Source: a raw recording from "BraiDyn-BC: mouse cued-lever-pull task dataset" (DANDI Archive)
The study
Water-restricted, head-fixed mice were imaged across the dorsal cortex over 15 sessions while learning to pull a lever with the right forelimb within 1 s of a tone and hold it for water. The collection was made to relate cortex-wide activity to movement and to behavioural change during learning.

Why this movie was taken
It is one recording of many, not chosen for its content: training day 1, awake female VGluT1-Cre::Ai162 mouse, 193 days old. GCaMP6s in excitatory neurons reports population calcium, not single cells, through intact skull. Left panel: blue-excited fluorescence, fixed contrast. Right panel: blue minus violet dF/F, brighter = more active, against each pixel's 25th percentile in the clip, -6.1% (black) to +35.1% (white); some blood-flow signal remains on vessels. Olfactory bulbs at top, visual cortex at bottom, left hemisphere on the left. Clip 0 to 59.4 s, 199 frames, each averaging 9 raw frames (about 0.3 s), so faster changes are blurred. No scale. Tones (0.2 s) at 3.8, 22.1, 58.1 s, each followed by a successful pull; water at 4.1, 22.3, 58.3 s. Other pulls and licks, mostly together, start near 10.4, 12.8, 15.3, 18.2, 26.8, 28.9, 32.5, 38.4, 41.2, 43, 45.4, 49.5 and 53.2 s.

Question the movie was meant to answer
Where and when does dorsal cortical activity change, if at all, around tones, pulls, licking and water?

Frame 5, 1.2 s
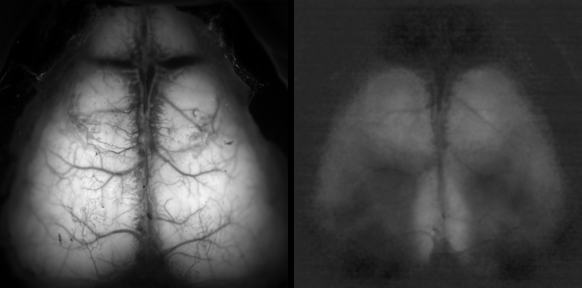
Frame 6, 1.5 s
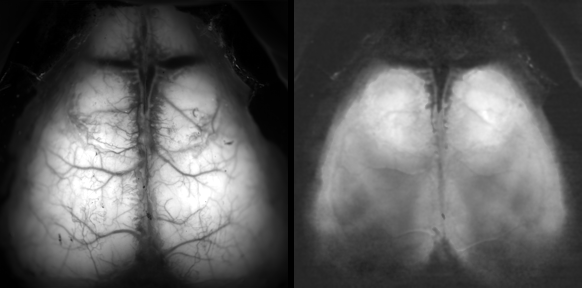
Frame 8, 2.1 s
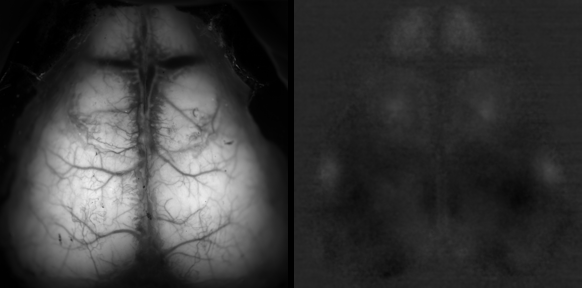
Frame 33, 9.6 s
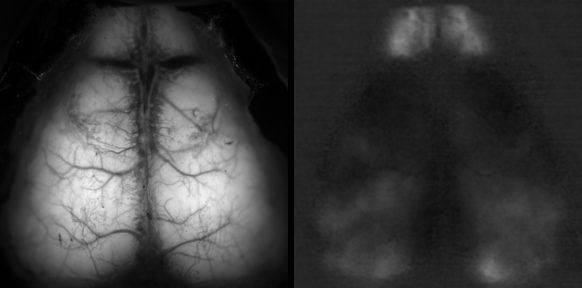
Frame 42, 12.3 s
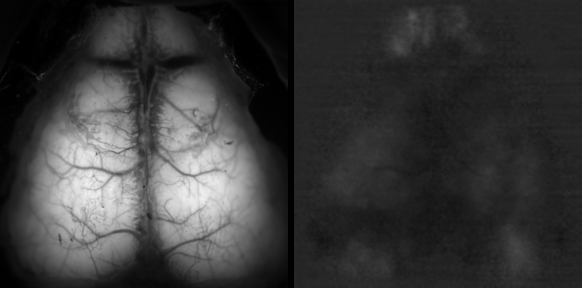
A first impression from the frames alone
Stereotyped bilateral frontal-motor bursts occur without a recorded pull or lick. Seen: nearly the same map (anterolateral frontal cortex strongest, lateral margins joining, posterior visual cortex low) appears at 1.5 s and 56.7-57.0 s with no recorded pull or lick, and at 26.7 and 42.9 s around pulls. A burst also occurs at 48.6 s without a pull. The bursts rise within one or two 0.3 s frames and mostly collapse in under a second. Notes 2 and 19 report little load-sensor movement around the two unprompted events. Known: some GCaMP6 lines show brief, symmetrical, anterolateral interictal-like events (PMC5604087). Inference: these could be such events, small orofacial movements, or arousal-linked synchrony. This matters because averages aligned to pulls would mix a burst generator with motor activity.

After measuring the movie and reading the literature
Brief frontal cortex bursts, some without recorded movement
In one mouse, very large half-second flashes hit both frontal cortices together; 13 of 17 over three sessions fall at the start of a lever pull and 4 have no recorded pull or lick, and the movies cannot say whether those four are unrecorded movements or abnormal spike-like discharges.

The decisive tests were not possible here: there is no LFP, behaviour video or 30 Hz signal. What follows separates what is seen from what is guessed.

Seen. Both anterolateral frontal cortices jump by 18-34% dF/F and fall again within a second seven times in one minute. Three of the seven, at 1.5, 48.6 and 57.0 s, have no recorded pull or lick at the time. Four of seven share nearly one map with little posterior activity (r=0.84-0.96); 41.1 s is cortex-wide, and 45.3 and 48.6 s match less well, so 'stereotyped' is only partly right. The bursts persist in blue fluorescence alone, and saturation, lamp flash and motion do not explain them. Averaging over 0.3 s hides their true width but did not create them.

The same mouse shows them in 3 of 3 sessions, 17 in all. Of three other mice, one clip each, two have none and #51 has weaker ones. Nothing can be claimed for the line or the dataset from this.

The strongest new measurement favours an ordinary motor link. In 13 of 17 bursts a pull starts 0-0.2 s after the peak frame begins, against 0.9 expected from circular shifts. With a wider window, drawing times only from quiet periods still gives only 4.9 (p<0.0003), and thresholds of 10-25% give 15/21 to 8/10. The windows were set after looking. Whether cortex or limb leads cannot be resolved at 0.3 s.

Against a simple motor account, 4 of 17 bursts have no recorded action, 34 of 47 pulls lack a burst, and non-burst pulls have other maps. Movements below the lever threshold could fill the gap. The load sensor does not decide: unprompted bins read 0.2-0.6, but 8 of 13 pull-linked bins also read 0.8 or less.

The epileptiform reading stays live. Position, symmetry, brevity and rate resemble PMC5604087, and one outlying mouse is what an affected animal would look like. Against it are the pull lock, amplitudes graded from about 10 to 39%, several maps, and the source paper's statement that its animals lacked such activity (Fig. S2 not seen).

Guess: movement-onset activity 60%, interictal-like events 25% (including those that jerk the limb), arousal-linked synchrony 12%, artefact 3%. The public 30 Hz imaging, 100 Hz face and paw video and resting sessions of #130 could settle it.

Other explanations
1) Interictal-like (epileptiform) events, about 25%, inferred; about 8 of these points for discharges that themselves jerk the limb or mouth and register as a brief pull or lick.
FOR: 17 events of 18-39%, 0.46-0.98 s wide, bilateral, anterolateral, about 0.1 per s, in 3 of 3 sessions of one mouse; up to 7.5-9.6 robust SD against at most 4.4 in the other three mice. This resembles PMC5604087.
AGAINST: the 13/17 pull lock, where that paper reports no obvious behavioural manifestations; no discrete amplitude cluster; several maps; the authors state that their animals lacked such activity. For the jerk version: burst pulls also include long bouts (26.8-27.7 s; 16.5-18.9 s on day 12).

2) Arousal- or state-linked synchrony without movement, about 12%. FOR: retrosplenial or cortex-wide components at 1.5 and 41.1 s; similar frontal flashes in #51 during its first 17 s without a pull or lick. AGAINST: frontal-only maps and the pull lock.

3) Optical, motion or processing artefact, about 3%. AGAINST: blue-only signal, regional maps, sub-0.2 px displacement.

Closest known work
Nearest: PMC5604087 (opened). Same: large, brief, bilateral, anterolateral GCaMP6 events, usually sparing visual cortex, at 0.1-0.5 Hz. Its Slc17a7-Cre;Camk2a-tTA;Ai93 mice were 1/5 affected and Slc17a7-Cre;Ai95 0/7. Differs: here VGluT1(Slc17a7)-Cre;Ai162 (not in its table), pull-locked, no LFP, no discrete cluster. Left as new: only a candidate affected mouse in this line and dataset, and the 13/17 coincidence with pull onset.
PMC12307678 (opened): the source; denies such events.
PMC9671502 (opened): motor-cortex widefield activity around self-initiated lever pulls and isolated body movements. Differs: slow averages, not large half-second bursts.
PMC12871110 (opened): recurring cortical motifs around spontaneous forepaw movements. Differs: no such burst class in the passages read.
PMC6086366 (Daigle 2018, Ai162): could not be opened, so an earlier report in Ai162 is not excluded.

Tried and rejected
Lamp flash, saturation, repeated frames, bulk motion and violet subtraction as causes: rejected. Low load as proof of stillness: rejected. One stereotyped class: only partly holds; over 17 events mean map correlation is 0.47 within pull-linked, 0.45 within unprompted and 0.52 between. A discrete amplitude cluster: not found in prominences; a template score leaves a sparse gap between 6.6 and 9.8, too few events to use. 'Only uncued pulls carry bursts' (13 of 41 uncued, 0 of 6 cued): not kept; 0 of 6 is too few, and the cued pull at 3.8 s on day 12 has a 20.0% peak with the same map (r=0.94) that misses only on width (1.15 s). Narrow large peaks as such are not abnormal: per pixel, up to 8 occur in visual cortex of #61 and 10 in posterior and lateral cortex of #51. Not testable here: 30 Hz timing, violet channel alone, video, LFP.

